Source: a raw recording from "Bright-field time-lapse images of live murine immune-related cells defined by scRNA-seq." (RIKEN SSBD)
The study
The depositors filmed single live mouse cells in bright field, then isolated each with an automated cell picker and assigned its type by single-cell RNA sequencing. One set covers three cell lines (T cell, leukemia, hematopoietic progenitor); another covers primary CD4+ T, CD8+ T and B cells from blood.

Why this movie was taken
It is one of many similar recordings, collected to pair label-free movies of individual cells with their sequenced type; it was not selected for any event. This cell was typed as the leukemia line; the three lines were apparently imaged as a mixture (inferred from the file name). Greyscale transmitted light, one focal plane, Nikon Ti2-E inverted microscope, 20x objective. Brightness is optical contrast and depends on focus; there is no fluorescent reporter. 30 frames, 1 min apart, 0 to 29 min. The field is a 32 x 32 µm crop, enlarged 4x to 400 x 400 px (0.08 µm per pixel as shown), with one fixed contrast and no frames dropped or averaged. The crop appears re-centred on the cell in each frame (inferred), so travel across the dish cannot be read. No treatment, stimulus or control is recorded; medium, temperature and substrate are unknown.

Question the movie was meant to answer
What do the shape, outline and internal texture of this cell look like over 29 min, and do they change?

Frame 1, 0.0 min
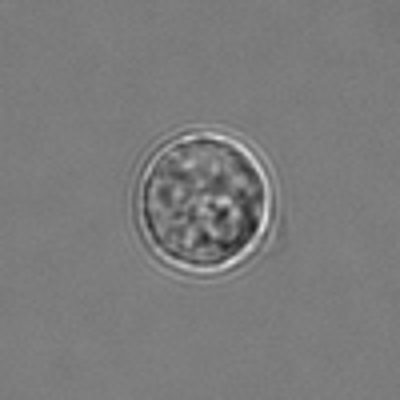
This is a single mouse leukemia cell, the type assigned by sequencing after filming. Leukemia lines of this kind usually grow in suspension: a large nucleus fills much of the cell, wrapped in a thin layer of cytoplasm packed with mitochondria, vesicles and endoplasmic reticulum. Under the plasma membrane, an actomyosin cortex pulls inward against the pressure of the cytoplasm, and without firm adhesion that balance makes a sphere. Local weakening of the cortex would let a bleb swell out, while directed actin assembly would push out a ruffle or a leading edge. With no label and no stimulus, the movie asks how much the outline and interior change spontaneously over half an hour.

At the start the cell is at rest in shape, an almost perfect circle about 10 µm across with no bleb, uropod or clear protrusion, which suggests even cortical tension and little or no spreading. A very faint patch just outside one flank could be a thin flap lying out of focus. The smooth, unbroken rim fits an intact membrane. The interior is coarsely granular and darkest toward one side. Organelles beside an off-centre nucleus could cause that, but other round cells of this set are darker toward the same side, so part of it is probably uneven illumination and it is a poor guide to where the nucleus lies. I cannot trace a nuclear envelope. Roundness alone could also fit a cell preparing for mitosis, but no chromosome plate is recognisable.

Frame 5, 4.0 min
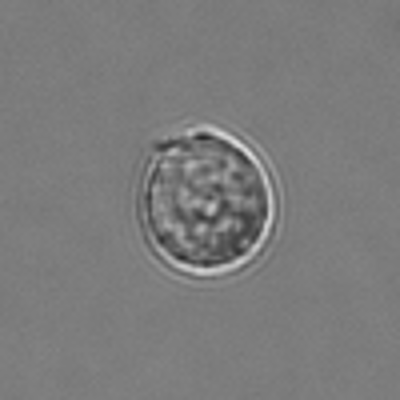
The cell has switched on protrusive activity at one pole while the rest of its cortex stays round and taut. A small fold appears there within the first minute. By 2 min it is a tapered finger about 3 µm long with a dense fold beside it, and the rim is broken or thinned well to either side. By 3 min a thin flap reaches out on the opposite flank of this pole next to a fine spike. Now most of this has been drawn back, leaving a low peak and a short flap.

Such thin, folded, pointed shapes fit ruffles and spikes built by local actin polymerisation better than blebs, which usually swell as smooth domes. Each lasts a minute or two, probably because nothing anchors it and the cortex pulls it in. The granules also rearrange from minute to minute, so the cell may be rolling, which could move protrusions in and out of focus.

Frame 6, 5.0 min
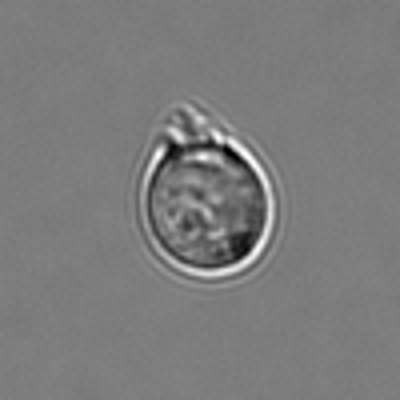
The cell has restarted protrusion at the same pole and now builds more there than at any earlier point. Within one minute the low peak and short flap are replaced by a crumpled cap, roughly 5 µm wide at its base and 3 µm tall, while the rest of the cortex stays smooth and rounded. Return to one site suggests a lasting polarity, probably local Rac-driven, branched actin assembly that outpaces retraction. It also makes free tumbling less likely, though smaller turns remain possible.

The cap's several folds still fit clustered ruffles better than a single bleb. However, a sharp arc continues the body's curve beneath it, and could be old cortex left behind by a bleb or simply the body's edge under the ruffles. Whether this pole is a front or a uropod-like rear cannot be told without the cell's travel.

The granules look smoother and a dense patch stands out roughly opposite the cap, but that side was already darker at the start, probably in part from uneven illumination. The stronger rim also suggests focus shifted, so the patch is weak evidence for organelle movement or for a polar axis.

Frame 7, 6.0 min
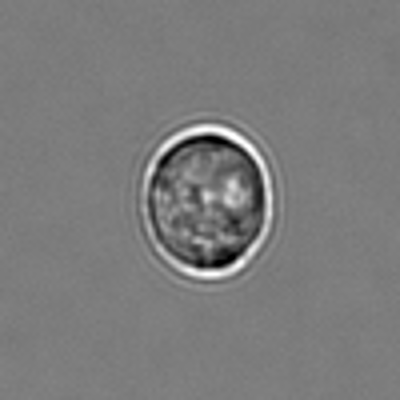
The cell has cleared the whole cap from its outline within one minute, and a smooth, continuous rim now closes over that pole. Retraction is the simplest reading: actin in the unanchored folds disassembles, and cortical tension pulls the membrane back in. Loss of about 3 µm in a minute or less matches the earlier short-lived protrusions, so this pole probably cycles between assembly and collapse.

The body has not returned to a circle. It is slightly longer along the cap's axis, by roughly 1 µm, and the sharp arc beneath the cap has gone. Some cap cytoplasm may have merged into the body, but this does not settle ruffles against a bleb.

Rolling is the main alternative. The dense patch opposite now sits further along the rim, the granules form a new pattern, and the flank beside the patch is slightly flattened. A turn could have carried the cap above or below the focal plane, so my earlier argument against tumbling is weaker.

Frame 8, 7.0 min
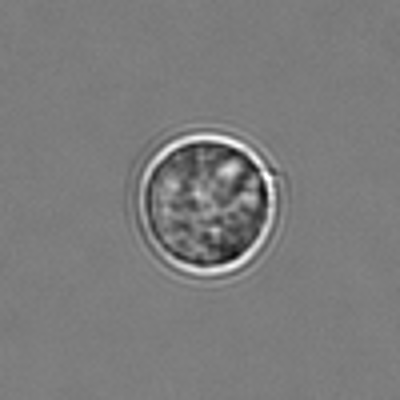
The cell has rounded up again, so its cortex has probably evened out its tension and pulled the stretched body back toward a sphere. The long axis shortens by about 1 µm while the width grows by roughly half a micron, and the flattened flank beside the dense patch is now curved. Shortening with slight widening fits relaxation at nearly constant volume better than a turn to an end-on view, which would shorten the outline without widening it. The width change is small enough for a focus shift to contribute.

Protrusion has not stopped entirely: a nub well under 1 µm now breaks the rim on the flank, nearly a quarter-turn from the former cap pole. It could be a new actin-driven spike, a remnant of the cap, or the edge of a fold lying mostly out of focus. The granule pattern cannot be matched to the previous minute. The dark side of the cell stays where it has been since the start, but that shading is probably partly optical, so rotation in any direction remains possible.

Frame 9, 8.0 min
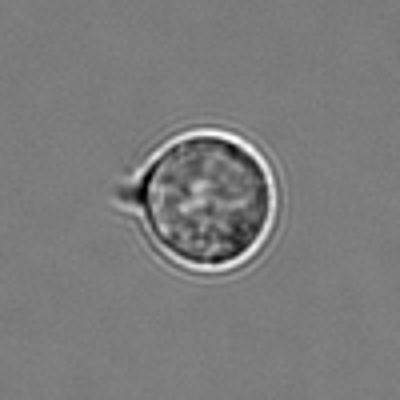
The cell has pushed out a single tapering protrusion, about 3 µm long and 3 µm wide at its base, where the rim was smooth a minute ago. It did not grow from the small nub, which lay almost across the cell and has now gone. The cortex beside the new base is drawn into straight shoulders, giving a teardrop outline, while the rest stays round. This fits local actin assembly pushing the membrane out, or a tip briefly held to the dish and under tension; a rounded bleb fits less well. The blurred tip probably leaves the focal plane, so its full length and any attachment are unknown.

The protrusion stands nearly a quarter-turn round the outline from where the cap was, so it does not support a fixed polar axis unless the cell has turned. The granules have again changed pattern and cannot test that; a turn could also have brought an existing protrusion into view. The dark wedge at its base may be thicker, folded cytoplasm or an optical edge.

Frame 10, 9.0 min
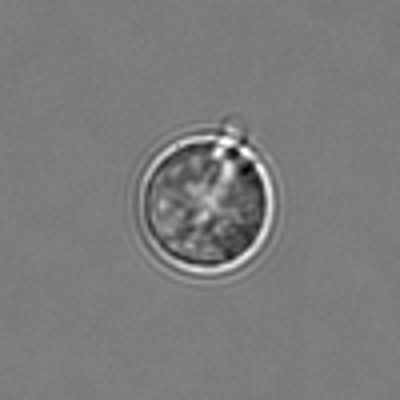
The cell has lost the tapering protrusion within a minute and shows a smaller, knobbly one elsewhere, a little over a quarter of the way around its outline. The straight shoulders are gone and the body is again almost circular, so the cortex has probably recovered even tension there, either by pulling the protrusion in or by releasing a brief attachment.

The new protrusion rises only about 1.5 µm. High-contrast spots and a streak reaching inward from its base suggest folded membrane lying partly over or under the body, as in a crumpled ruffle, though a small bleb or refractile vesicles remain possible.

The new site lies close to where the cap stood at 5 min, so the cell may have returned to a favoured patch of cortex after one protrusion elsewhere, or actin assembly may be switching between sites. The granules cannot be matched to the previous minute, so rotation, or tilting that hides one protrusion and reveals another, could also contribute.

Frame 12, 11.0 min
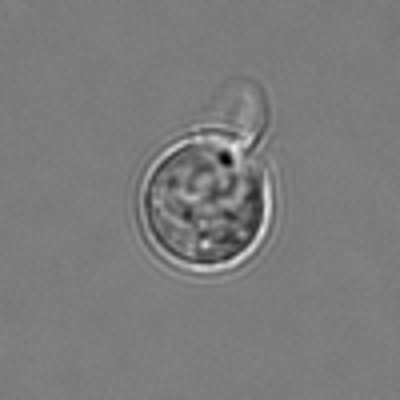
The cell nearly clears the knobbly protrusion by 10 min, then within the next minute sends out its largest extension so far, a curved lobe about 5 µm long and over 4 µm wide, narrowing toward its base. At 10 min only a tiny spike remained, beside a slightly flattened stretch of rim. The new base lies in the same sector, so this patch of cortex probably stayed weakened or primed for actin assembly.

The lobe is smooth, rounded and apparently free of granules, which makes blebbing more plausible here than my earlier preference for ruffles suggested: pressure could push clear cytoplasm through a cortical gap. Its faint contrast and one indistinct edge fit a thin actin-driven sheet equally well, or a lobe leaving the focal plane. The body rim is interrupted beside the base, but overlap could cause that.

A dense spot about 1 µm across sits just inside the base, perhaps a vesicle or folded membrane. The rest of the body stays round, so the change is local, though an out-of-focus lobe tilting into view remains possible.

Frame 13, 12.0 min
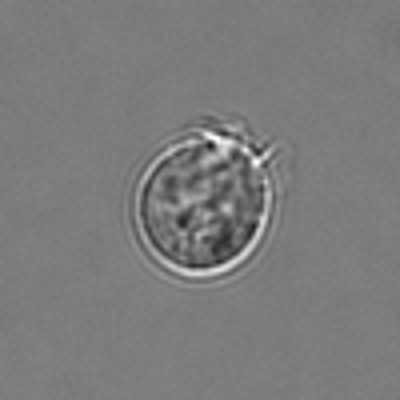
The cell has withdrawn most of its large lobe within a minute, leaving a low, crumpled fringe and one fine spike about 1.5 µm long along the same sector. At least 3 to 4 µm of extension is gone, probably because actin in the lobe disassembled or contracted and membrane was gathered into folds faster than it could be smoothed away. This fits a collapsing thin sheet, but a retracting bleb can also wrinkle as it regains a contractile cortex, so the question stays open.

The disturbed rim now spans roughly 5 to 6 µm and is flattened, so the active zone is wider than the lobe's narrow base, while the rest of the cortex stays smooth. Activity here since about 9 min supports a locally primed patch.

The dense spot at the base has gone; a smaller one further along the rim may be the same body displaced, or the shadow of a fold. Elsewhere the granule pattern can be followed from the previous minute with almost no turn, which argues against rotation or a marked tilt and favours true withdrawal of the lobe.

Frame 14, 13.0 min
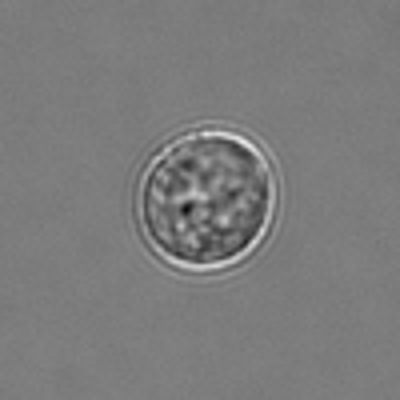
The cell has absorbed the remaining fringe and spike within a minute, and its cortex has probably regained control over the whole active patch. The 5 to 6 µm stretch that was flattened and crumpled is now smoothly convex, so pressure and tension are roughly back in balance there. A tiny break in the rim near one edge of the old site could be a last fold. The adjacent flank is slightly straighter than the rest, so the body is not quite circular.

The granules are easy to follow across this minute: a dark granule, the lighter band beside it and many of their neighbours keep their arrangement and turn together by about 20° in the plane. That is too small to carry the active patch out of view and leaves little room for tilting, so it favours true retraction. It also suggests the granules are held in a common cytoplasmic network rather than churning freely over a minute. The smooth finish does not separate ruffle disassembly from bleb healing.

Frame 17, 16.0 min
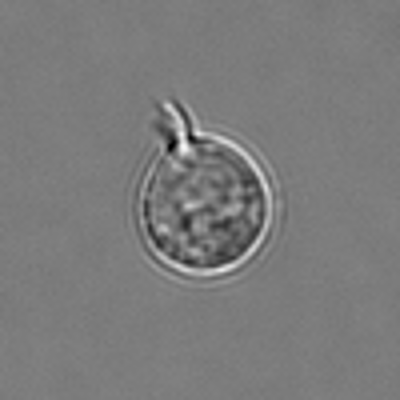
The cell has started another round of protrusion, so the smooth outline at 13 min was only a pause. By 14 min a knot of high-contrast folds about 4 µm across lies around the tiny break in the rim, barely rising above the body. A minute later it has shrunk to a spike with a faint thread, further along the rim, and by 16 min a curved, ridged flap reaches 3 to 4 µm out, back near the knot's site.

The ridges fit a thin actin-driven sheet folded or seen edge-on better than a smooth bleb. The sites shift but stay within roughly one-sixth of the outline, so actin assembly probably wanders within a primed sector. One flank is straight, giving a slight teardrop that suggests local cortical tension or brief attachment.

The granule pattern can be followed through each of these minutes, and the dark granule and lighter band have turned by only about 20 to 30° in all. The cell is therefore not rolling, and the return to one sector belongs to the cortex itself, though brief tilting could still move some folds through focus.

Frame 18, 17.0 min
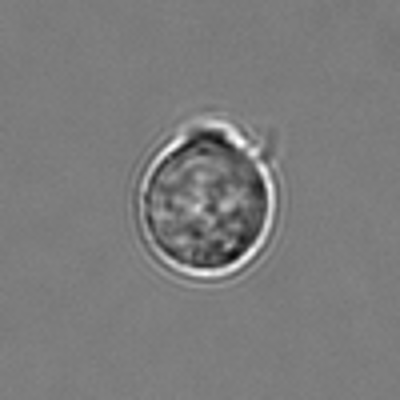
The cell has pulled in or folded away the 3 to 4 µm flap within a minute, and membrane activity now appears further along the cortex. A smooth, low dome about 4 µm wide and 1 µm high sits next to the former flap base, with a bead-like fold and a faint, short spike beyond it. Together they extend the active zone to nearly a quarter of the outline, while the rest of the rim stays round.

The dome's smooth, continuous edge fits a shallow bleb better than the ridged flap did, with pressure lifting membrane over weakened cortex; the spike still suggests local actin assembly. Both processes may operate in this cell, although a ruffle seen face-on could also look smooth. The dark band beneath the dome could be cortex or an optical edge.

The granules keep their arrangement over this minute but turn together by about 20°, in the opposite direction to the shift in activity. Rotation therefore cannot explain the move: the active site has passed to different cortex, and has travelled further over the cell's own surface than the outline alone suggests.

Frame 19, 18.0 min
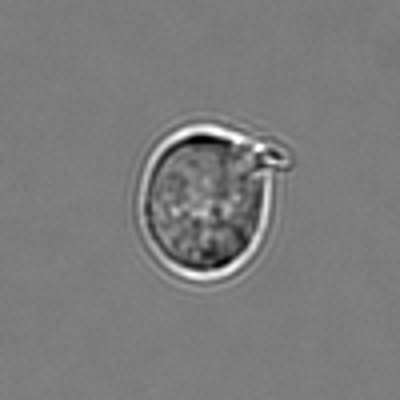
The cell builds a pointed outgrowth where the bead-like fold and short spike lay, while the dome broadens into the body instead of being drawn back. The outgrowth reaches about 2 µm beyond the body, and its folded, loop-like edges fit a curled actin-driven flap better than a smooth bleb. The rim is interrupted for 3 to 4 µm at its base, where high-contrast spots suggest gathered membrane or small vesicles.

The former dome keeps its height while its shoulders fill out, so the whole body is now an oval, nearly 12 µm long along the dome's axis and about 10 µm wide. That fits cytoplasm pressing into a wide stretch of yielding cortex, a broad bulge more than a ruffle that flattened. The dark band beneath it is now a thicker crescent under a smooth rim, so it does not by itself mark a bleb's old cortex.

Straighter shoulders lead to the outgrowth, whose tip may be briefly held to the dish, or contractile tension may be concentrated around its base; neither can be tested here. A central dark granule and its lighter neighbours nearly keep their places, making a large turn unlikely over this minute.

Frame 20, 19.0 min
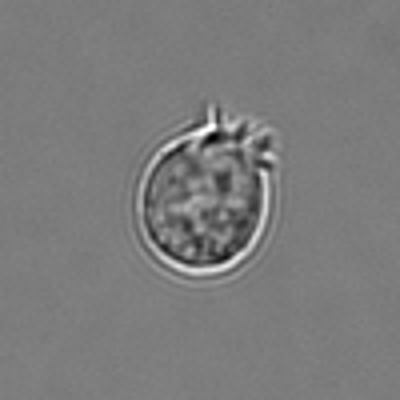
The cell has replaced its single pointed outgrowth with a crown of small folds, spreading protrusion back along the cortex toward the former dome. The outgrowth is reduced to a short stub. Between it and a new, straight spike nearly 2 µm long, about 5 to 6 µm of previously mostly smooth rim is now broken into several ridges rising 1 to 1.5 µm. This multi-ridged edge resembles the 5 min cap and fits clustered actin-driven ruffles better than one bleb, probably with assembly switched on at several points in the primed sector. Crumpling of membrane from the collapsing outgrowth could contribute, but would not readily explain a spike at the far end.

The shoulder beside the outgrowth has relaxed, while the cortex leading to the spike is now straighter, so tension seems to follow the active edge. The opposite rim stays smooth and round. The dark crescent has shrunk to a patch at the spike's base. Granules are hard to match and the rim is thinner, so a focus change or slight tilt may have revealed some folds.

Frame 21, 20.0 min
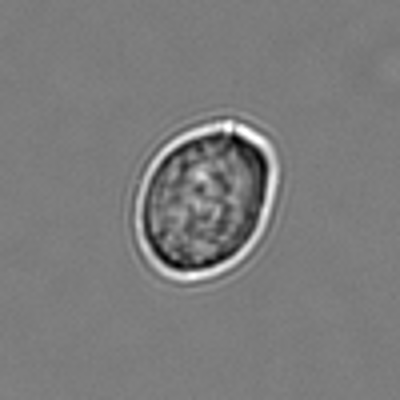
The cell has cleared the whole crown of folds within a minute, and the oval shape it has had since 18 min reaches its greatest stretch. The body is now nearly 13 µm by 10 µm, about 1 µm longer than two minutes ago, and its long axis has swung by some 30° from the former dome toward the sector where the folds stood. A blunt corner marks the old stub, with a nearly straight edge between it and a bead on the rim. That bead lies near the former spike and is probably its last gathered membrane.

The stretch began with the dome at 17 min, before the crown formed, so collapse of the folds cannot be its only cause. More probably the cortex of this sector has been yielding for several minutes, with cytoplasm pressing in while ruffles formed and collapsed over it; the final lengthening as the folds go resembles the 6 min sequence. A smoother, granule-poor crescent under the corner and adjacent flank fits fluid cytoplasm filling a broad, shallow bulge, though an off-centre nucleus could also shape it.

The thicker rim and unmatched granules point to a focus change or tilt, which could hide some folds and exaggerate the elongation.

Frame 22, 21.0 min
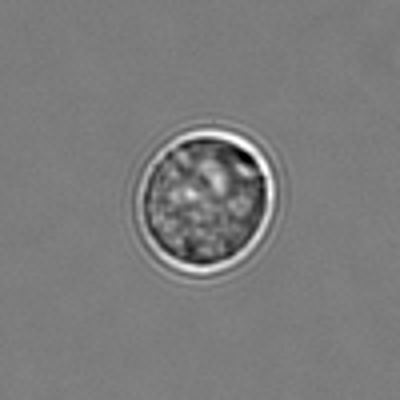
The cell has rounded up within a minute, probably as its cortex regained even tension across the yielding sector and pushed the bulged cytoplasm back into the body. The long axis drops from nearly 13 to 11 µm, the width grows by a few tenths of a micron, the blunt corner and straight edge curve over, and the bead disappears from a now continuous rim.

As at 7 min, shortening comes with slight widening, which fits a stretched body relaxing toward a sphere. The outline covers about 8 to 9% less area, much as expected when an elongated body becomes rounder and taller, and a thinner, better-focused rim could add to it; real volume loss this fast is less likely. Some granules line up with the previous minute after an in-plane turn of about 25°, which argues weakly against a tilt to an end-on view.

The former protrusive sector is smooth but still distinctive inside: a paired dark and light patch, each part 1.5 to 2 µm long, lies just beneath its rim. This is probably membrane gathered into a fold, or a fluid-filled vesicle closed off by collapsing ruffles (macropinocytosis), but no closure was seen.

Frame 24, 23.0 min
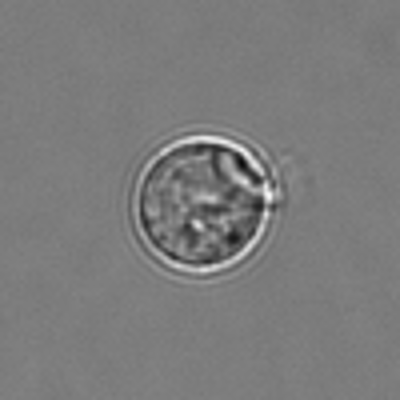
The cell has gone through another fast cycle of protrusion and collapse that starts in the same sector and reaches beyond it. By 22 min its cortex sends out two spikes, about 2 to 2.5 µm long and 5 µm apart, with a small knob beside one. One spike stands within the old crown's sector; the other and its knob lie past its edge, though a turn of the cell over the last minutes could account for part of that shift. By 23 min a compact knot about 1 µm high and a very faint arc outside it remain, probably a thin flap out of focus. The narrow spikes fit actin-driven protrusion, and the nearly circular body shows no lasting bulge.

Beneath a slightly flattened stretch of rim between the former spikes, the cell now has a smooth-edged, granule-poor crescent, roughly 5 µm by 2.5 µm. It could be a ruffle folded over or under the body, an invagination, or clear cytoplasm inside an old cortex. A large macropinosome is possible, but no closure is visible. The smaller patch at 21 min was not recognisable at 22 min, so it may not be the same structure, weakening my vesicle suggestion; tilt or focus could also hide and reveal it.

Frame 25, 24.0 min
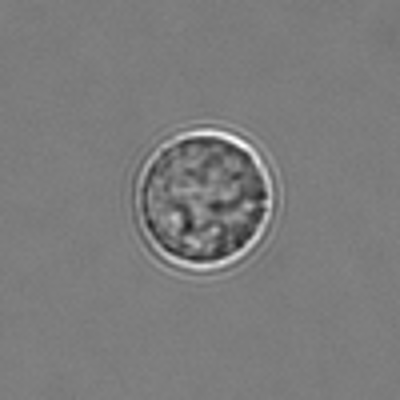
The cell has cleared its last protrusions and smoothed its cortex again, ending the cycle that began at 22 min. The knot and the faint outer arc are gone, and the flattened stretch between the former spikes now curves outward, so tension and pressure have probably evened out there. A bright spot with dark flanks just inside the rim marks the knot's site, probably a remaining fold or a small vesicle.

The granule-poor crescent has vanished within the same minute. A sealed macropinosome of that size would usually persist for minutes as it moved inward and shrank, so a ruffle folded over or under the body, or an open invagination that flattened out, now seems likelier. A vesicle leaving focus is not excluded.

A central dark streak and a dark granule near the rim roughly keep their places, arguing against a large turn. Elsewhere a dark arc and brighter patches have appeared, through organelle movement or a small tilt or focus shift.

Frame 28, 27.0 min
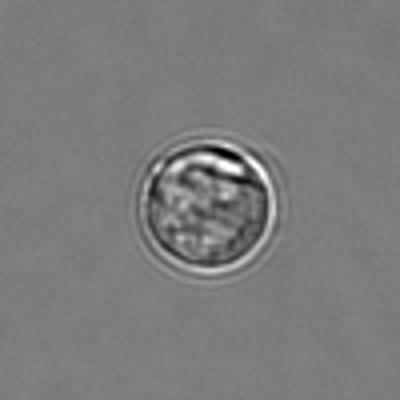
The cell has run another brief protrusion cycle, then gathered a large fold-like structure inside a nearly smooth outline. At 25 min it reactivates the knot site seen at 24 min: a fine spike reaches almost 2 µm out, and sharp-edged folds extend about 4 µm inward across the body. This fits actin-driven ruffles lying partly over or under the cell. By 26 min they are gone, leaving a slightly angular outline and a bright patch nearly opposite.

By 27 min the cell is round again, about 10 µm across, but a bright band 6 to 7 µm long with dark borders lies beneath the rim, roughly a quarter-turn from the spike site. It is probably a folded ruffle or a cleft in the membrane; a fluid-filled vesicle or clear cytoplasm under the rim is also possible. A bead on the rim beside it hints at remaining surface folding.

Granules cannot be matched, so the cell may have rolled a ruffled surface into view. "Smooth" at 24 min therefore describes only the outline, and I cannot tell whether activity moved to a new sector.

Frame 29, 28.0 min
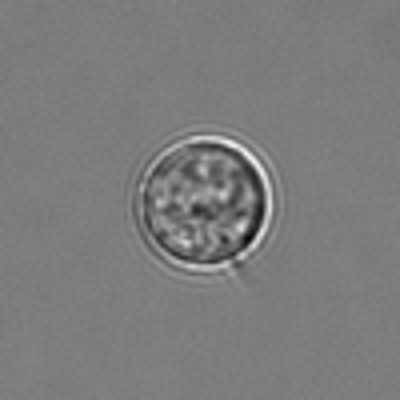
The cell has cleared the large internal fold within a minute and now sends out a new fine protrusion on nearly the opposite side. The 6 to 7 µm band has given way to ordinary granular cytoplasm, with no sign of it moving inward or shrinking. That favours a surface ruffle or open cleft that flattened out over a fluid-filled vesicle, though it could have rolled or tilted out of focus.

The new spike is faint, straight and about 2.5 µm long, fitting a slender actin bundle or a retraction fibre held to the dish. Its base breaks the rim beside a small dark spot, perhaps folded membrane. The body stays about 10 µm across and circular, so the cortex bears this without wider deformation.

The opposed sites need not mean polarity has reversed: granules cannot be matched, and a faint rim bead, if it is the one seen at 27 min, has shifted about 2 µm, hinting at rotation.

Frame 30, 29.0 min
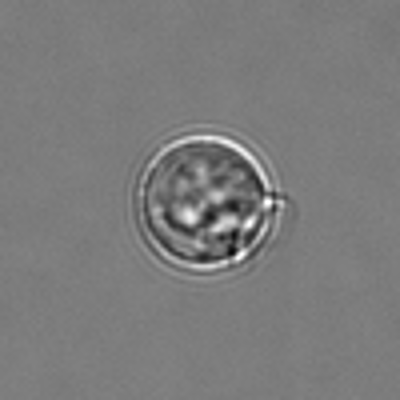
The cell has drawn in or lost the fine spike and turned the cortex from its base onward into a broader ruffling zone, still active as the movie ends. A bright fold remains at the old base, and a beaded knob now stands about 1.5 µm out, some 5 to 6 µm further along the rim. Between them the rim is thin and uneven. Strong light and dark bands spread inward beneath it across much of that half of the body, fitting actin-driven ruffles folded over or under the cell; vesicles or a focus shift could add to them.

The faint rim bead opposite and a few granules in the quieter half roughly keep their places, so local remodelling is likelier than a whole-cell roll over this minute, though a small tilt remains possible.

Over 29 min, then, the cell repeatedly protrudes and retracts within minutes, yet its body keeps returning to a near-circle about 10 µm across, suggesting a cortex that restores even tension. Ruffles fit most events; blebbing may contribute.

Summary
This rounded mouse leukemia cell holds its body near a 10 µm sphere while its surface repeatedly protrudes and recovers. Probably local actin assembly pushes out folds and spikes, and the contractile cortex, with little lasting adhesion, pulls them back within a minute or two. The cell starts smooth (0 min), builds a crumpled cap by 5 min and clears it by 6 min. A tapering protrusion gives it a teardrop outline at 8 min. Its largest extension, a 5 µm lobe, appears at 11 min and is mostly gone at 12 min. After a smooth pause at 13 min, a ridged flap (16 min), pointed outgrowth (18 min) and crown of folds (19 min) follow. Meanwhile a dome at 17 min broadens and the body becomes oval, stretching to nearly 13 by 10 µm at 20 min before it largely rounds up at 21 min. Further short cycles run from 22 to 28 min, and at 29 min one sector is still ruffling. Ruffles fit most events. Blebbing remains possible for the smooth forms at 11 and 17 min. No division or lasting spreading is seen.

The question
The movie answers this partly. The outline clearly changes: it is smooth and round at 0 and 13 min, carries protrusions at 5, 8, 11, 16, 19 and 29 min, and is oval from 17 to 20 min. The body nevertheless returns close to a circle, so the changes are mostly local and reversible. The interior is coarsely granular throughout, but no nucleus or organelle can be identified. The granules can be followed from minute to minute between 11 and 17 min, turning by no more than about 20° per minute, so the cell is not rolling then. At many other times the pattern changes within a minute, and one focal plane cannot separate organelle movement from tilt, rolling or focus change. The darker side of the cell is probably partly uneven illumination. A one-minute interval misses how protrusions start and collapse. This behaviour is not shared by every cell of the line: of three other cells typed as leukemia, two kept a tail-like projection throughout with ruffling elsewhere, and one was mostly rounded with brief protrusions but elongated at the start and end.

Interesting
1. Protrusions cluster in sectors, and the active site moves along the cortex from 16 to 18 min. From 16 to 17 min the granules turn the opposite way, so rotation does not explain that move. This could reflect a cortex primed by earlier actin activity, or a travelling actin wave. Confidence is fairly good for clustering from 11 to 17 min and low for a wave. Film F-actin with a fixed surface mark, with and without Arp2/3 inhibition.

2. Twice the body elongates toward the protrusive sector, is longest once the folds have cleared (6 and 20 min), and shortens and slightly widens a minute later (7 and 21 min). The second stretch began with the dome at 17 min, before the folds collapsed, so cytoplasm may push into softened cortex whether or not ruffles are being lost. Confidence is low to moderate, with two events and possible tilt. Fast z-stacks with a myosin reporter, plus ROCK inhibition, would test it.

3. A granule-poor crescent (23 min) and a bright internal band (27 min) each vanish within a minute. Macrophage macropinosomes take many minutes to shrink (PMC9203271), so overlying ruffles or open clefts seem likelier than sealed macropinosomes, but confidence is low. A membrane dye with fluorescent dextran, washed out to reveal retained fluid, would distinguish them.

